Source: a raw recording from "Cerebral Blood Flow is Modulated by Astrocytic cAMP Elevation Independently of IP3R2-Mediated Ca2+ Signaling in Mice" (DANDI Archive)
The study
The authors ask whether a rise in cAMP in mouse cortical astrocytes changes blood vessel diameter, and whether that needs calcium release through the IP3 receptor type 2. Many recordings use a light-driven cAMP-making enzyme; startle sessions are among the comparisons.

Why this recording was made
It is one of several startle sessions in awake mice, not chosen for what it shows; it may be uneventful. The mouse is a 22-week-old female with Mlc1-driven Pink Flamindo in astrocytes, which brightens as cAMP rises. The cortex is seen from above, across both hemispheres, with a one-photon macroscope; vessels are dark and single cells are not resolved. Left: fluorescence, fixed contrast, gamma 0.7. Right: smoothed change from the first 16 s, mid-grey none, black -7.6%, white +7.6%. Blood volume, movement and bleaching also change brightness. There are 150 frames, 0.8 s apart (4 raw frames averaged), 0 to 119.2 s, excerpted from a longer recording. Small sideways shifts were corrected, bleaching was not. Startle times are not stored; one probably falls near 24 s, inferred from jolts in this series. Scale not recorded; the view may be rotated or mirrored.

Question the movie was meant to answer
Does brightness over the cortex change during the startle session, and if so when, where, and could something other than cAMP explain it?

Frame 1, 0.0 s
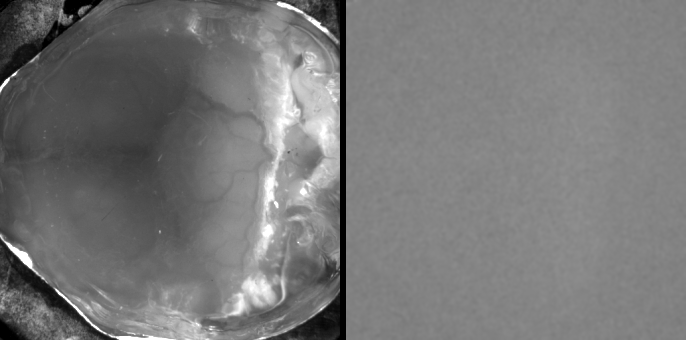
The astrocytes of this awake mouse's cortex appear to be at their resting cAMP level. The change signal is an even mid-grey across both hemispheres, only about 0.3–0.6% above the mean of the 16 s baseline to which this frame belongs, so a value near zero is expected.

Astrocytes tile the cortex and wrap its vessels with endfeet. Here they carry Pink Flamindo, a red sensor that brightens within about 5 s when cAMP binds its Epac1-derived domain (PMC5544736). In other work, startle drives locus coeruleus neurons to release noradrenaline widely. Its β-adrenergic receptors act through Gs and adenylyl cyclase to raise astrocyte cAMP, while α1 receptors raise calcium through IP3. The cAMP arm is the slower one: sustained noradrenergic stimulation took about 33 s to bring it to its peak, and startling air puffs gave no significant rise (PMC6981284). Any cAMP response here should therefore be slow, broad and possibly absent, and the wider study asks whether such cAMP changes vessel diameter.

Branching surface vessels stand out dark because haemoglobin absorbs the light. If arousal dilates them, added blood would dim the sensor without any fall in cAMP, and constriction could mimic a rise. The cortex's uneven raw brightness probably reflects sensor expression, illumination and window clarity rather than regional cAMP differences, and the very bright band along one edge is probably tissue or bone at the window margin. Single astrocytes are not resolved, so any change will be a population signal.

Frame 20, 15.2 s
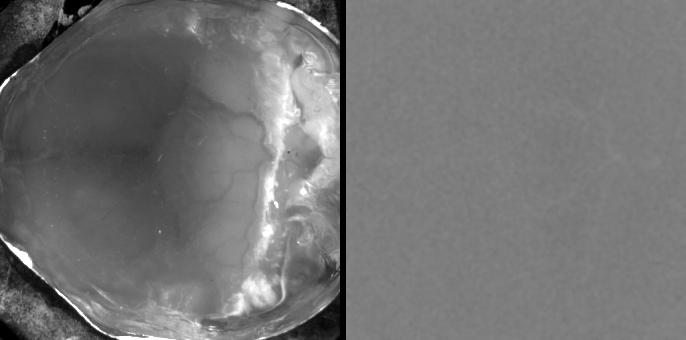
The cortex stays close to rest through the baseline, wavering by a few tenths of a percent, and no regional cAMP event stands out in the astrocytes. Pink Flamindo brightness falls from just above its mean to about 0.25% below it by 4 s, recovers near 6 s, dips again at 8–10 s and rises near 12 s. Swings up and down over a few seconds are not bleaching, which should only fall; the structures outside the window decline smoothly by less than 0.2%, and that is the more likely bleaching component. Spontaneous changes in blood volume would fit the wavering better, and small body movements are known to drive such changes in awake mice (PMC8802326).

The 8–10 s dip is deepest, about 0.4%, in a band beside the bright margin. The midline and the curved surface vein also follow the swing, slightly darker than their surroundings near 5 s and slightly brighter near 13 s, as if their blood content or oxygenation wavered, while the view itself hardly shifts. None of this needs cAMP, and it sets the background against which any startle response must be judged.

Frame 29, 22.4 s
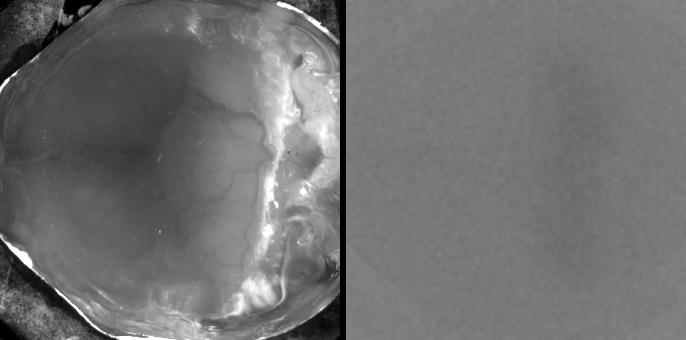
The tissue now dims, most likely because its vessels are taking up more blood rather than because astrocyte cAMP is falling. Both hemispheres slip by about 0.6% between 16 and 21 s, and from about 19–20 s a diffuse band crossing the midline in the vessel-bearing region beside the bright margin darkens further, by roughly 1%. By 22.4 s the band persists while cortex farther from that margin has partly recovered, so uniform bleaching cannot explain it. A weaker dip in the same band came and went at 8–10 s, which suggests a recurring spontaneous change.

In other awake-mouse studies, small movements or arousal shifts change blood volume in both hemispheres over seconds (PMC8802326), and the added haemoglobin absorbs sensor light. That would fit the bilateral shape and the speed, but the large vessels do not darken selectively. Some stretches even stay slightly brighter than the tissue around them, so any added blood would probably lie in unresolved small vessels. A slight tilt or focus change, or a real cAMP dip, remains possible. The dimming begins before the inferred 24 s startle, so it is probably spontaneous unless that time is wrong.

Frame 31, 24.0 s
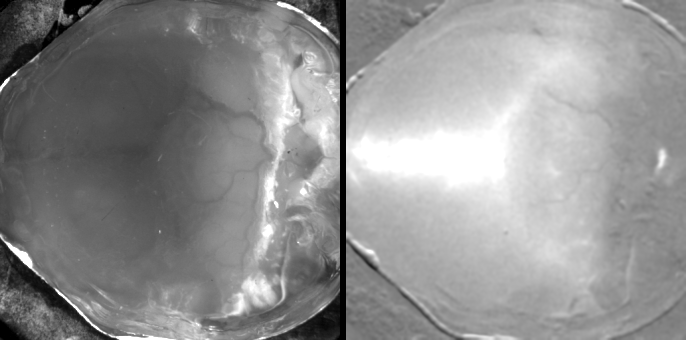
The startle has probably arrived, and the first response looks more like movement and displaced blood than astrocyte cAMP. At 23.2 s the window rim gains relief-like edges, a sign that the head or brain shifted, while the cortex gains only 1–2%, most along the midline. By 24.0 s both hemispheres are about 4% above baseline and the midline exceeds the +7.6% limit, with weaker arms diverging around the vessel-bearing region.

A jump this large within 0.8 s is faster than I would expect from noradrenaline acting through adenylyl cyclase and Pink Flamindo. The midline, dark in the raw view, probably overlies the superior sagittal sinus. In other mouse work, even small body movements raise intracranial pressure (PMC8802326), so blood squeezed from veins could briefly unmask fluorescence. Rapid noradrenergic constriction could contribute. Thin dark lines along large vessels fit displacement or a calibre change. An early cAMP rise is not excluded; a slower signal outlasting the movement would support it better.

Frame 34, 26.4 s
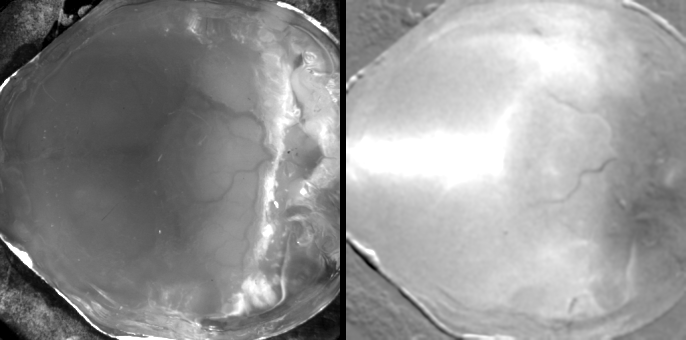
The cortex holds most of its brightening for about 2.4 s, but it has already turned downward, so there is no slow build-up of the kind astrocyte cAMP would add. Both hemispheres peak near 5% at 25.6 s, the midline at about 10%, and both ease by 26.4 s; only one flank beside the vessel-bearing region is still level or edging up, near 7%. The view stays displaced throughout, so the mouse is probably still moving or bracing, and blood squeezed from its veins would keep unmasking Pink Flamindo. The strongest signal still follows the midline and its diverging arms, which could mark venous sinuses, so blood remains the strongest candidate.

The surface vessels now split in sign: one curved branch becomes brighter than its surroundings from 24.8 s, while its joined neighbour darkens. Narrowing of one and widening of the other is possible, but a small lasting brain shift across differently oriented vessels could do the same. Part of the tissue beyond the bright margin darkens meanwhile, and the structures outside the window do not brighten, so illumination has not simply risen everywhere.

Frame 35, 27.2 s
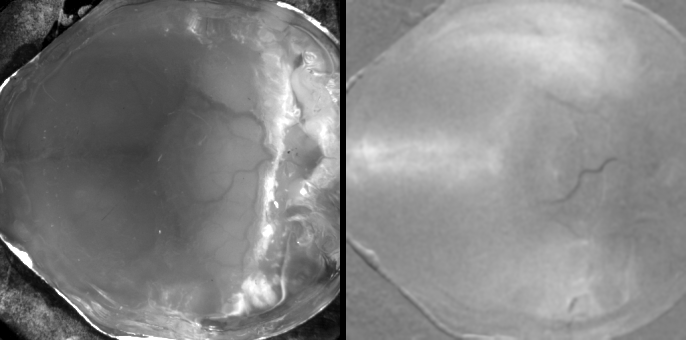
The cortex loses most of its brightening within 0.8 s, so most of that signal was probably movement and displaced blood, not astrocyte cAMP. The midline drops from beyond +7.6% to about 4%, both hemispheres from above 4% to about 1.5%, its diverging arms nearly vanish, and the relief along the window rim largely flattens, as if the mouse relaxed, the brain settled and the sinuses refilled. Phosphodiesterases must clear cAMP before Pink Flamindo dims, and in other work noradrenaline-driven cAMP outlasted a minute (PMC6981284).

The surface vessels now separate. The branch that had turned bright fades with the rim relief, so displacement probably explains it. Its neighbour stays dark, which makes dilation with added haemoglobin more likely there, although a small residual shift is possible.

A modest brightening remains along the midline and on both flanks near the bright margin. Lingering blood displacement could explain it, as could a smaller, slower cAMP rise; its persistence will be more telling than the peak.

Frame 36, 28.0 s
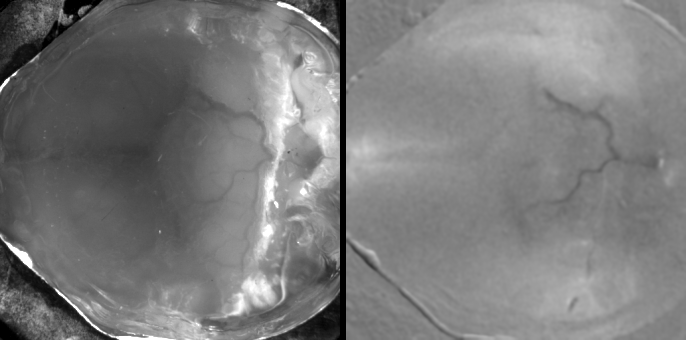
The joined surface vessels now appear to hold more blood than at baseline, while the broad brightening keeps collapsing, so haemoglobin dominates this moment more clearly than astrocyte cAMP. Both branches, and the short trunk where they meet, darken together, including the curved branch that was bright a few seconds ago. Its reversal supports displacement as the cause of that brightness.

Branches running in different directions, dark without a consistent bright partner edge, fit dilation or refilling better than a sideways shift. Some shift persists, though, because relief sharpens again along one side of the window rim. If these are arterioles, dilation about 4 s after the probable startle would be plausible; if veins, they may be refilling as pressure falls. The frames cannot tell which.

The midline shrinks to a faint streak, strongest at its far end, as expected if the sinus refills. The flanks stay slightly bright but are fading too, so a slower cAMP signal remains possible but is not yet evident.

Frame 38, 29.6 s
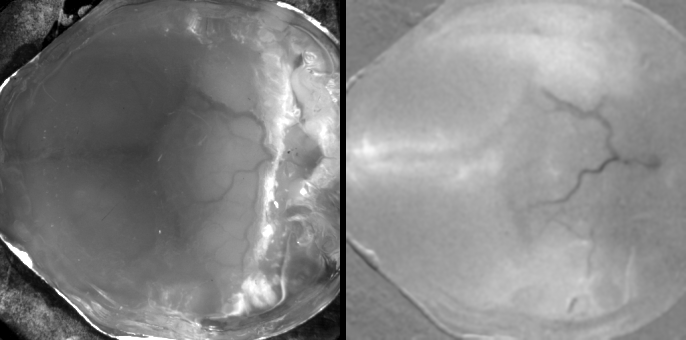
The cortex brightens again, most likely because the mouse moves a second time and blood is squeezed out once more. At 28.8 s the view shifts as far as it did at the first jolt, and most of the gain comes in that same frame; at 29.6 s the shift has largely relaxed while both hemispheres gain a little more, to about 2%. The change is strongest beside the midline, near 4%, and on the flanks.

The midline pattern has changed. Two bright bands now flank a darker central line, probably because the sagittal sinus still holds blood while adjacent tissue brightens. Both joined surface branches remain dark, and finer vessels begin to show faintly nearby, which argues against a general emptying of surface vessels.

An astrocyte cAMP rise fits less well. About 5 s after the probable startle is early for it: in other work noradrenaline-driven cAMP took about 33 s to peak, and startling air puffs raised it little (PMC6981284). Unresolved capillaries that lose blood under pressure would brighten the tissue while the larger vessels stay dark, and persistence remains the test for anything slower.

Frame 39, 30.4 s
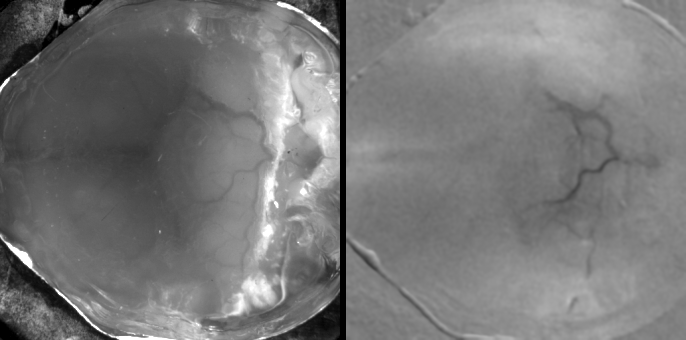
The second brightening also collapses within 0.8 s, so it fails the persistence test and was probably mostly another episode of movement and displaced blood, not a rise in astrocyte cAMP. The paired bands beside the midline shrink to a faint trace at the far end, and central cortex falls to about 0.2–0.7% below baseline. cAMP clearance usually takes many seconds. The view itself does not shift between these two frames, so this fall is a change in blood rather than the brain settling back.

The surface vessels go the other way: both joined branches stay dark, and finer side branches and an inner vessel connecting them stand out. This progression over about 3 s, in vessels of several orientations, strengthens the case for dilation or refilling, and blood entering unresolved vessels would also dim the tissue between.

Only the flanks stay modestly bright, at 1–2.5%. A small cAMP rise there could be partly masked by blood, but nothing yet separates it from lingering blood displacement.

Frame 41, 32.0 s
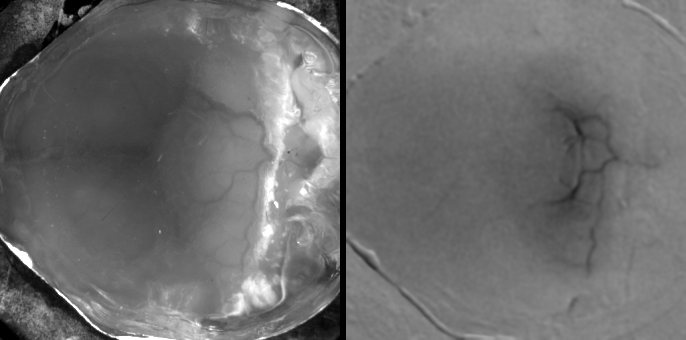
The whole exposed brain is now filling with blood, and no net brightening is left that would need astrocyte cAMP. Both hemispheres sink to about 1.3–1.7% below baseline over 1.6 s and the vessel-bearing region beside the bright margin to more than 2.5% below. The flanks, my last candidates for a cAMP rise, fade to baseline or below in the same time, which fits returning blood better than cAMP clearance. The midline streak vanishes too, briefly becoming a thin dark line at 31.2 s, as expected if the sinus refilled.

Darkening spreads through the surface network. The main trunk and outer loop hold about steady, while an inner connecting vessel, finer side branches and a long branch toward one flank darken strongly. Soft dark halos also develop around the far ends of both main branches, probably blood in unresolved vessels. The view does not shift over this interval, so displacement did not produce the spread. About 8 s after the probable startle, arousal-driven dilation is plausible, though venous refilling is not excluded, and a small cAMP rise could be masked beneath the haemoglobin.

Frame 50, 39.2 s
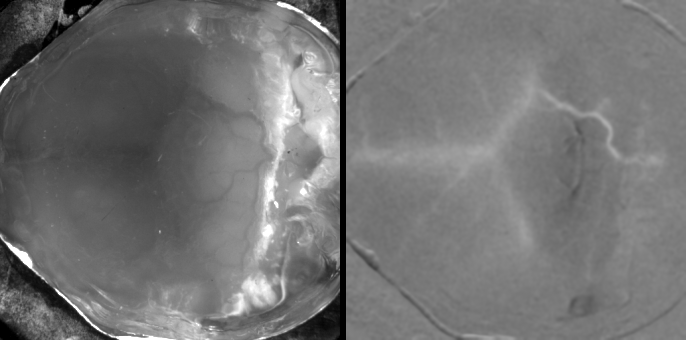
The veins now brighten selectively, probably because their blood absorbs less light rather than because astrocyte cAMP has risen. From 33.6 s a Y forms along the midline and both diverging arms, strengthens steadily to about 1.2% above its surroundings by 38.4 s, then levels off. Fine tributaries converge on it. The curved outer surface branch, dark at 32.0 s, turns bright and joins one arm, suggesting that it is a vein. The window rim's relief stays much the same meanwhile, so displacement cannot account for this slow rise.

Dural sinuses have no astrocyte endfeet, and the hemispheres between them climb only from about 1.5% below baseline back to it. In other work, flow rising beyond oxygen use washes deoxyhaemoglobin from veins, which lets more red light through; venous narrowing would look similar.

The dark zone between the arms is deepest at about 32.8 s, some 3% below baseline, and then fades, as if hyperaemia were subsiding. The inner connecting vessel stays dark while the veins turn bright, so it may be an artery that is still dilated. If the arms are transverse sinuses, the tissue between them is probably midbrain or cerebellum rather than cortex.

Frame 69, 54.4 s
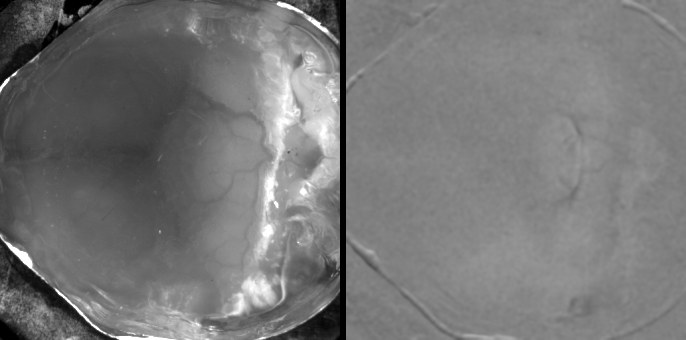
The veins return most of the way to their baseline absorption over 10–13 s, as expected if a wave of extra blood flow has passed and their deoxyhaemoglobin is recovering; venous narrowing that relaxes would look similar. The Y and the curved outer vein hold their brightness to about 42–43 s and then weaken. The outer vein has lost its contrast by about 53 s; the midline is below half its peak by 49.6 s and still faintly bright at 54.4 s. The window rim keeps its relief throughout, so displacement did not drive this reversal.

The dark zone between the arms also clears, and tissue around the inner connecting vessel ends slightly brighter than baseline. That vessel stays dark, with thin dark side branches visible from 49.6 s, so either it remains dilated or a small residual shift still outlines it.

A faint, diffuse brightening builds on both flanks from about 42 s, reaching about 1% on one and 0.5% on the other, and outlasts the venous signal. Its slowness suits astrocyte cAMP better than the earlier jumps did, and bleaching would go the other way, but blood volume falling below baseline is equally possible.

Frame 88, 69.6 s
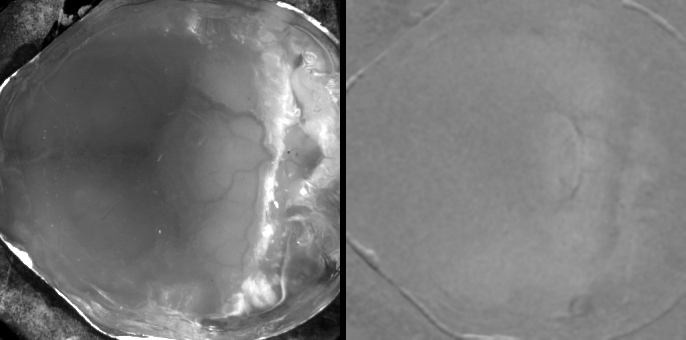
The brain settles into a weak, sustained brightening that suits slow astrocyte cAMP better than the earlier jolts did, but remains ambiguous. By 69.6 s one flank and the tissue around the inner connecting vessel are about 1.1–1.2% above baseline and the other flank about 0.9%, each having crept up slightly, while the midline and central cortex stay within 0.5% of baseline. Structures outside the window fall slowly meanwhile, so bleaching alone would not brighten the tissue. Blood volume resting below its baseline could, and uneven bleaching or focus could shape the pattern. Stronger sensor expression in these rawly brighter regions would also make a cAMP signal easier to see there. In other work noradrenaline-driven cAMP rises and lasts on this scale, yet startling air puffs gave no significant rise (PMC6981284). A similar faint glow follows the jolt in four other startle sessions of this series, which makes chance drift less likely but does not separate cAMP from blood.

The inner vessel keeps its dark stretches and a paired bright edge, so lasting dilation and a small displacement of the brain beneath the window both remain possible. The window rim's relief flickers off in single frames, but the entire view moves with it by the same tiny step, so this is image alignment and says nothing about the vessel. No renewed venous Y marks a second hyperaemic wave.

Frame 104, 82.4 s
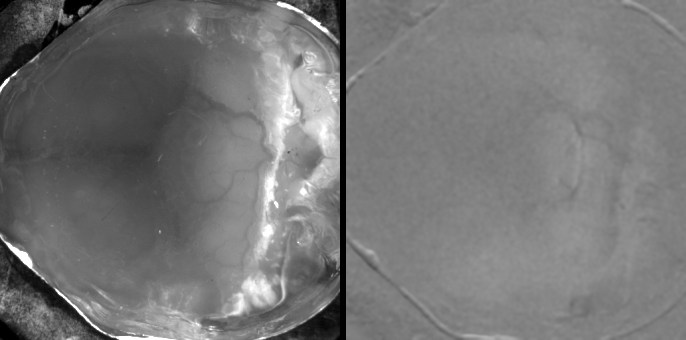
The tissue keeps its faint glow almost level until about 79 s, then dims by roughly 0.2–0.5% within 3–4 s, most likely because slightly more blood enters it. The fall reaches the midline, both hemispheres, the flanks and the tissue around the inner vessel together, which is too abrupt for bleaching and quick for clearance of astrocyte cAMP; it resembles the dimming that preceded the first jolt. By 82.4 s the midline lies about 0.3% below baseline, while the flanks and the tissue around the inner vessel stay 0.5–0.9% above it. This regional difference still permits a small cAMP elevation, but it cannot be separated from uneven bleaching or altered blood volume.

The inner vessel keeps the same dark stretches and adjoining bright edge, and the window rim keeps its relief. Arousal-driven dilation in other awake-mouse work usually subsides within tens of seconds, so a persistent small displacement seems at least as likely as lasting dilation. No venous Y reappears, so nothing here suggests another wave of excess blood flow.

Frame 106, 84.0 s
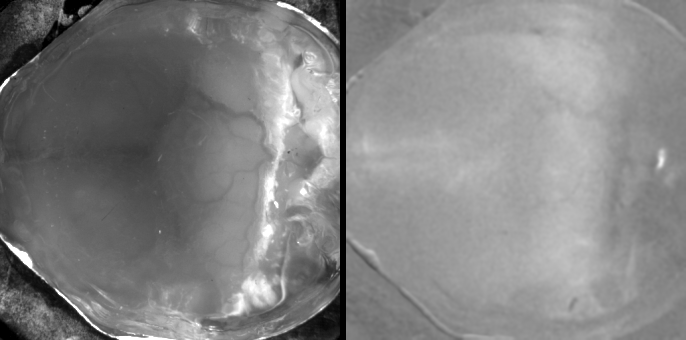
The mouse has probably moved or been aroused again, and both hemispheres brighten too abruptly for astrocyte cAMP to be the main cause. At 83.2 s the gain is slight and mostly near the bright margin; by 84.0 s it spreads across the cortex by roughly 2–3%, strongest on the flanks, around the inner vessel and in two bands beside a darker midline. This resembles 29.6 s, when the signal collapsed within a second, so blood squeezed from small vessels is again likely, with rapid constriction possible. Outer corners beyond the window barely change, which argues against a general rise in illumination. Other startle sessions in this series jump near 24 s but not near 84 s, so this movement is probably spontaneous rather than a second startle.

The inner vessel's paired dark and bright edges fade at 83.2 s, before the broad rise, and are nearly gone by 84.0 s, although the window rim has not moved. Dilation would hardly reverse so fast, so a shift of the brain beneath the window, rather than of the whole view, now best explains that long-lasting outline. An early cAMP contribution remains possible, but only persistence after the movement would support it.

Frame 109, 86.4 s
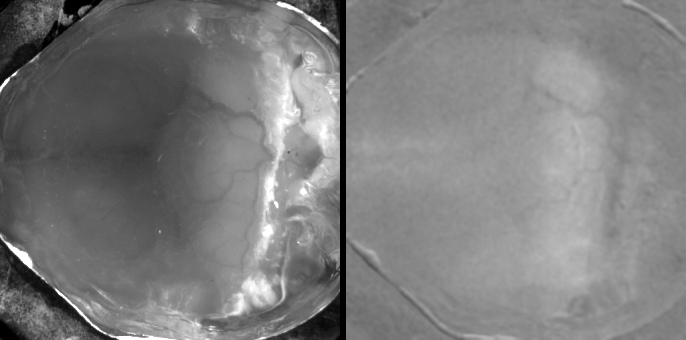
The cortex brightens to a brief peak at 84.8 s and then loses much of it, fast along the midline but only partly beside the bright margin, so most of this surge is movement and displaced blood rather than astrocyte cAMP. Paired bands beside the midline, near 5%, a faint diverging arm and the flanks lead. By 86.4 s the midline is down to about 1.4% and central cortex below 1%. Blood squeezed out of the sinus and nearby small vessels as the mouse moved, then refilling them, fits better than cAMP, which normally clears more slowly.

One flank and the tissue around the inner vessel keep about half of their gain. At 86.4 s they are still about 2.5–2.8% above baseline, well above the 0.6–0.9% they had before the movement. Small vessels there may not have refilled yet, a brain shift near the bright margin could add to it, and a cAMP contribution is possible, although the rise itself was too abrupt for cAMP.

The inner vessel's outline returns with its contrast reversed, bright where it had been dark, while the window rim sits almost where it was before. A brain shift the opposite way, or a vessel holding less blood, would do this. The curved outer branch is faintly dark at the peak.

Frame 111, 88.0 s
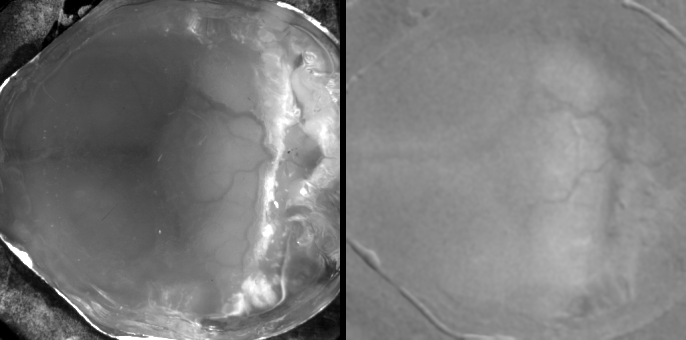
The surface vessels now appear to take up more blood, as they did after the first jolt, so haemoglobin rather than astrocyte cAMP accounts for the newest change. The curved outer branch darkens at 87.2 s and stays dark. The winding branch that joins it darkens along most of its course by 88.0 s. These are the two vessels that darkened together at 28 s, and their differently angled stretches lack a consistent bright partner edge, while the window rim changes little, so displacement alone explains this poorly. The inner connecting vessel does not share it; it keeps its bright outline, which still marks some residual shift or less blood there.

The delay of about 4–5 s from the first movement resembles the sequence at 28–30 s, which fits arousal-driven dilation or venous refilling. The midline falls to about 0.8%. The tissue around the inner vessel and one flank hold near 2.7–2.9% at 87.2 s and then ease to about 2.4–2.5%. This residue outlasts the movement by a few seconds, so a cAMP contribution is not excluded, but it is already shrinking as the vessels darken, which favours blood returning.

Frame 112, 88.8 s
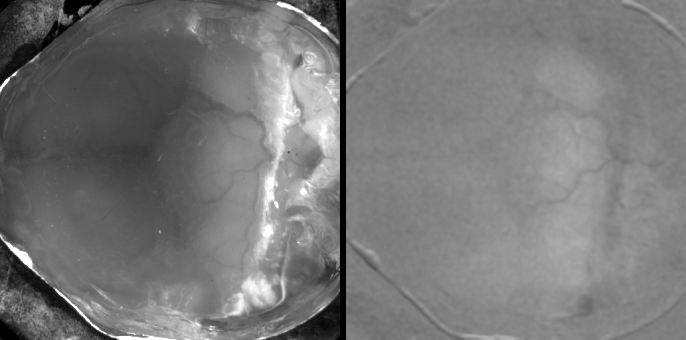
The two joined surface branches keep their extra blood while the surrounding tissue settles, so this interval extends the vascular response and adds no sign of rising astrocyte cAMP. The winding branch is as dark as at 88.0 s and looks smoother and more continuous. The window view shifts by only a few hundredths of a pixel, which favours dilation or venous refilling over displacement, although one frame cannot settle which. The inner connecting vessel still shows its faint bright outline.

The tissue dims by about 0.4–0.7% in this single step: the midline to about 0.2%, the brighter flank to 1.7% and the tissue around the inner vessel to 1.9%. Small vessels refilling would do this. Those last two regions remain about 1% above their level before the movement but are falling, so any cAMP contribution there is still small and unproven.

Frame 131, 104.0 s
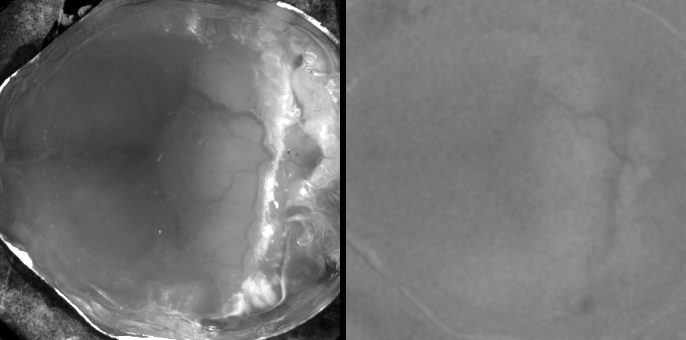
The winding surface branch gives up its extra darkness within about 5 s, as expected if a brief dilation or venous refilling has passed. It remains visible at 91.2–92 s and is essentially gone by about 94 s. The relief along the window rim also flattens at 91.2 s, but the entire view shifts by one tiny step there, so that change reflects image alignment rather than the brain settling. A dark line along the bright margin strengthens meanwhile, most likely a slight shift of that steep edge.

The veins show no clear bright Y after this movement, unlike after the first; the curved outer vein is only about 0.2% brighter than its surroundings at 96–99 s, so any extra flow was probably too small to clear much deoxyhaemoglobin.

The tissue around the inner vessel falls to about 1.2% by 93 s and holds there until 98 s. From then on the whole exposed brain dims, by roughly 0.5–0.9% in 6 s, and the midline reaches 0.7% below baseline by 104.0 s. The curved outer vein darkens again from 101.6 s and the midline becomes slightly darker than the cortex beside it. Dimming this quick, and shared with veins, points to more or less-oxygenated blood rather than bleaching; falling astrocyte cAMP could contribute, but no delayed rise follows the movement.

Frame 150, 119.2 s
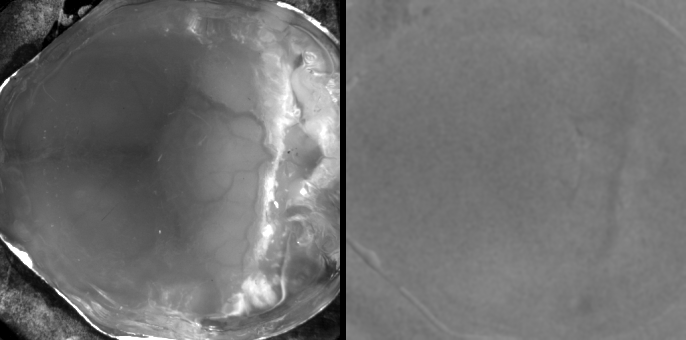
The veins complete a slow swing in blood content, while the tissue shows no late rise in astrocyte cAMP. The curved outer vein, the same one that brightened at 39 s, darkens along a small loop and the stem near the bright margin, is clearest at about 107–110 s and is almost gone by 114 s. The midline and both diverging arms join it as a faint dark Y, about 0.2% below the cortex beside them: the pattern of the earlier venous brightening with its sign reversed, as more venous blood or more deoxyhaemoglobin would produce. Both hemispheres sink with it to about 0.7% below baseline by 109 s and then level off. The window rim does not move. The inner vessel's thin dark and bright edges return from about 108–112 s, probably mainly displacement.

The glow around that vessel and on the flanks fades to baseline or a few tenths of a percent below, as added blood, bleaching or falling cAMP would produce. Across the session, brightness clearly changed, but the large changes fit movement and blood better than cAMP; a small, slow cAMP rise after the first jolt is neither shown nor excluded.

